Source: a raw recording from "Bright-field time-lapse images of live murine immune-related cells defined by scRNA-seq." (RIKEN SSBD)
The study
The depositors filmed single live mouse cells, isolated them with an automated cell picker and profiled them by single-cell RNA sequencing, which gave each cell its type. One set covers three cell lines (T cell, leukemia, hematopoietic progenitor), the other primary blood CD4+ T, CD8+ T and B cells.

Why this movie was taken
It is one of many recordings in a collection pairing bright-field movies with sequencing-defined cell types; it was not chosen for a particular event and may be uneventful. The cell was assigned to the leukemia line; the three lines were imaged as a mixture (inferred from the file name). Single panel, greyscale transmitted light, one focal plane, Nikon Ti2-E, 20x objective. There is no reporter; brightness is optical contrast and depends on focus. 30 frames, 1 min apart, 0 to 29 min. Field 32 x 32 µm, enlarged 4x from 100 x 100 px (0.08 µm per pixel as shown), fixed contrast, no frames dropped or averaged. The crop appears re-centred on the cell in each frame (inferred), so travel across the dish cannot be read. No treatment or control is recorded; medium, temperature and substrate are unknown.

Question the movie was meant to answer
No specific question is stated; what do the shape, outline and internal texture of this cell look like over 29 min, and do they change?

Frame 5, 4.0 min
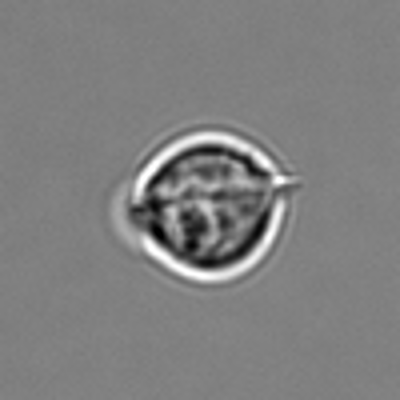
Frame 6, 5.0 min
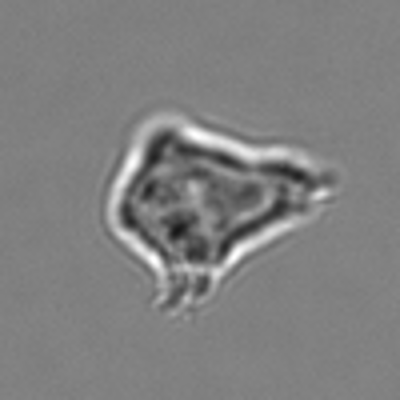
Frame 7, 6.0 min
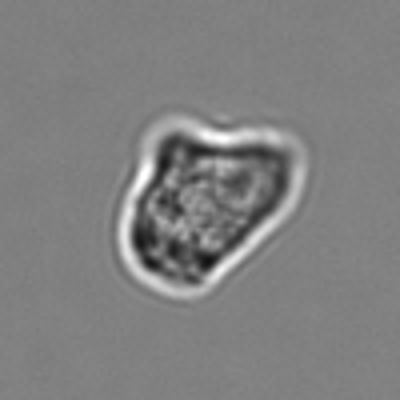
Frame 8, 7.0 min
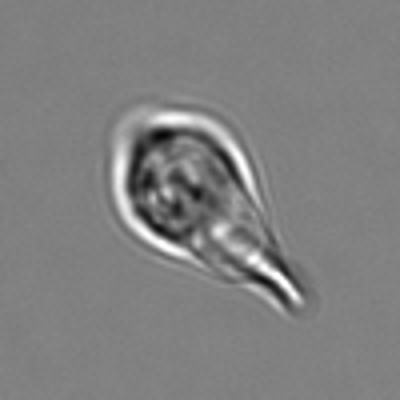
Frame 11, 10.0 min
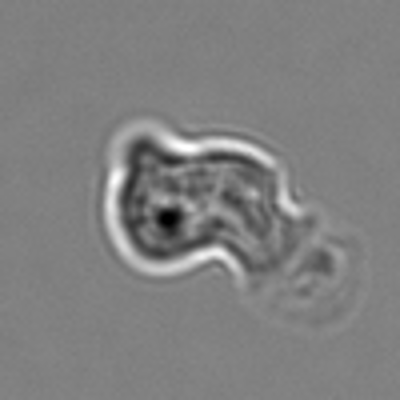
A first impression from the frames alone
The large faint fans are each followed within a minute by whole-cell compaction. Seen: conspicuous faint, arc-edged fans or outer fringes stand ahead of the cell at 3, 10, 13, 20 and 26 min, and the cell is shorter in the next frame every time (4, 11, 14, 21, 27 min). Two of these compactions, at 4 and 14 min, are the fastest steps in the notes. The smaller flap or fan at 1 and 18 min is followed by elongation or filling instead. Inference: fan opening may trigger rear contraction, for example through membrane tension or a front-to-back signal, or both may be phases of one cycle. A cell at its longest must shorten next, so part of the pattern could be regression to the mean, and five cases at one-minute spacing are few.

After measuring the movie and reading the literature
Cell shortening after thin fans is mostly ordinary cycling
A crawling mouse leukemia cell was shorter one minute after each of five chosen frames with a faint fan, but it usually shortened after any long frame, and of two other leukemia cells one leaned weakly the same way and one the opposite way.

Tests that came out against the claim, or could not be run, come first. Cause cannot be tested: there is no actin, myosin or tension reporter, frames are a minute apart, and the re-centred crop hides which end moved. Applied to every frame, a fixed fan cut-off does not give a clean rule: 6 of 9 or 6 of 8 frames above 5.5 um2 are followed by shortening, and 5 of 7 or 5 of 6 above 8 um2. Repetition is not established in two of two testable leukemia cells, which lean in opposite directions.

What is seen: one leukemia cell lengthens and rounds from minute to minute, and in five named frames a faint arc-edged sheet lies beyond one end. With the sheet left out, the body is shorter in the next frame in five of five, by 1.3 to 6.2 um. The sheet looks like a thin lamella; brightfield cannot prove it.

Why this is mostly ordinary: length here has almost no memory, and the change regresses on current length with slope about -1. Of frames at least as long as the shortest named one, 14 of 18 or 19 shorten, so five of five has a probability near 0.2. Shortenings of 4.7 to 6.4 um start with almost no fan at 7, 15 and 23 min. Fans at 18 and 22 min, larger than the one at 26 min, precede elongation, the second the largest in the movie.

What speaks against that reading: the five frames shorten about 2.5 um more than the rest predict (SE 1.1), although they were picked with the outcome visible. Every adjusted estimate in this cell is negative, -0.08 to -2.8 um, none below one-sided p 0.08. plate8_11 from the same plate is negative or zero, reaching p 0.015 at one of ten settings, uncorrected; plate15_69 is positive throughout, +0.5 to +1.2 um. My earlier pooled near-zero averaged these opposite signs. This cell alone has little power against a 2.5 um effect, and a 1 um effect is open in all. T-line and progenitor movies have no large fans, so they do not test the link.

The fans are not produced by contrast or enlargement, but focus and threshold shift the fan-body border, most at 10 min, and selecting five examples favours the pattern.

The nearest opened paper, PMC2864235, already describes crawling as cycles of protrusion and contraction deforming the whole cell. Front-to-rear signalling and tension mechanisms exist but are untested here. No source paper was found. A fan-to-shortening delay is all that would be new, and it is not established.

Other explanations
1. Fan and shortening are successive phases of one cycle, a weak real association without causation (about 18%): for, negative estimates in this cell and in plate8_11; against, opposite sign in plate15_69 and no length autocorrelation at lags 1-3 in this cell. 2. Fan opening triggers rear contraction by membrane tension or signalling (about 8%): for, the same estimates; against, large shortenings without fans and elongation after two fans. Cause, order within a minute, and rear versus front movement are untested: no actin, myosin or tension reporter, one-minute frames, re-centred crop. 3. Optical or processing artefact (about 4%): the fixed contrast, bicubic enlargement and absence of averaging should not create one-sided arc-edged fans 2.4-7.5 um beyond the body, above the noise threshold. Focus can change how much of a thin sheet counts as body: at 10 min the body step is -1.3 or -5.2 um depending on threshold. One-minute sampling can miss whole fan events. The choice of five examples is the strongest excerpting effect.

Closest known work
Nearest: PMC2864235 (passages read): states that immune cells crawl by cycles of protrusion and contraction that deform the whole cell, and measures alternating pseudopod protrusion and retraction. Same: the cycle. Differs: fluorescence and skeleton analysis, no test of a thin fan as a predictor of whole-cell shortening. PMC5980085 (passages read): fast fibroblasts repeatedly extend and contract on gels; no fans. PMC7380942 (passages read): RhoA/Rac1 waves run from front to rear and end in rear retraction; a possible coupling, but with FRET probes and far slower (rear reached at 1518 s in the model). PMC4900667 (passages read): neutrophil protrusion raises membrane tension, which limits actin assembly; not rear contraction. PMC6863396 (passages read): low rear tension promotes rear retraction in 3D matrix, opposite to a simple high-tension trigger. Gauthier et al. 2011 (tension coordinates exocytosis and contraction in spreading) seen only in a reference list, not opened. Left as new: only a possible fan-to-shortening timing, not established here.

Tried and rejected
My first pooled result for the two other cells (+0.05 to +0.10 um, null SD about 0.55) averaged opposite signs; it is replaced by per-movie tests and should not be read as a clean zero. The spiked -3 um effect was recovered in that pool, and per movie a -2.5 um effect would stand at 2.4-3.7 null SD in the other two cells, but only 1.3-2.4 in this cell, so this movie alone cannot exclude it and none of them can exclude 1 um. plate8_11 reached one-sided p 0.015 at one of ten settings and 0.046 at another, uncorrected. Earlier mask replaced because of notches. plate15_69 frames at 0 and 28 min lost part of the body at threshold 14 and were excluded; its frame at 16 min touches the crop border; some outlined areas there and in plate8_11 are debris or ruffles. Not done: blind scoring by a second person, a thickness measure.

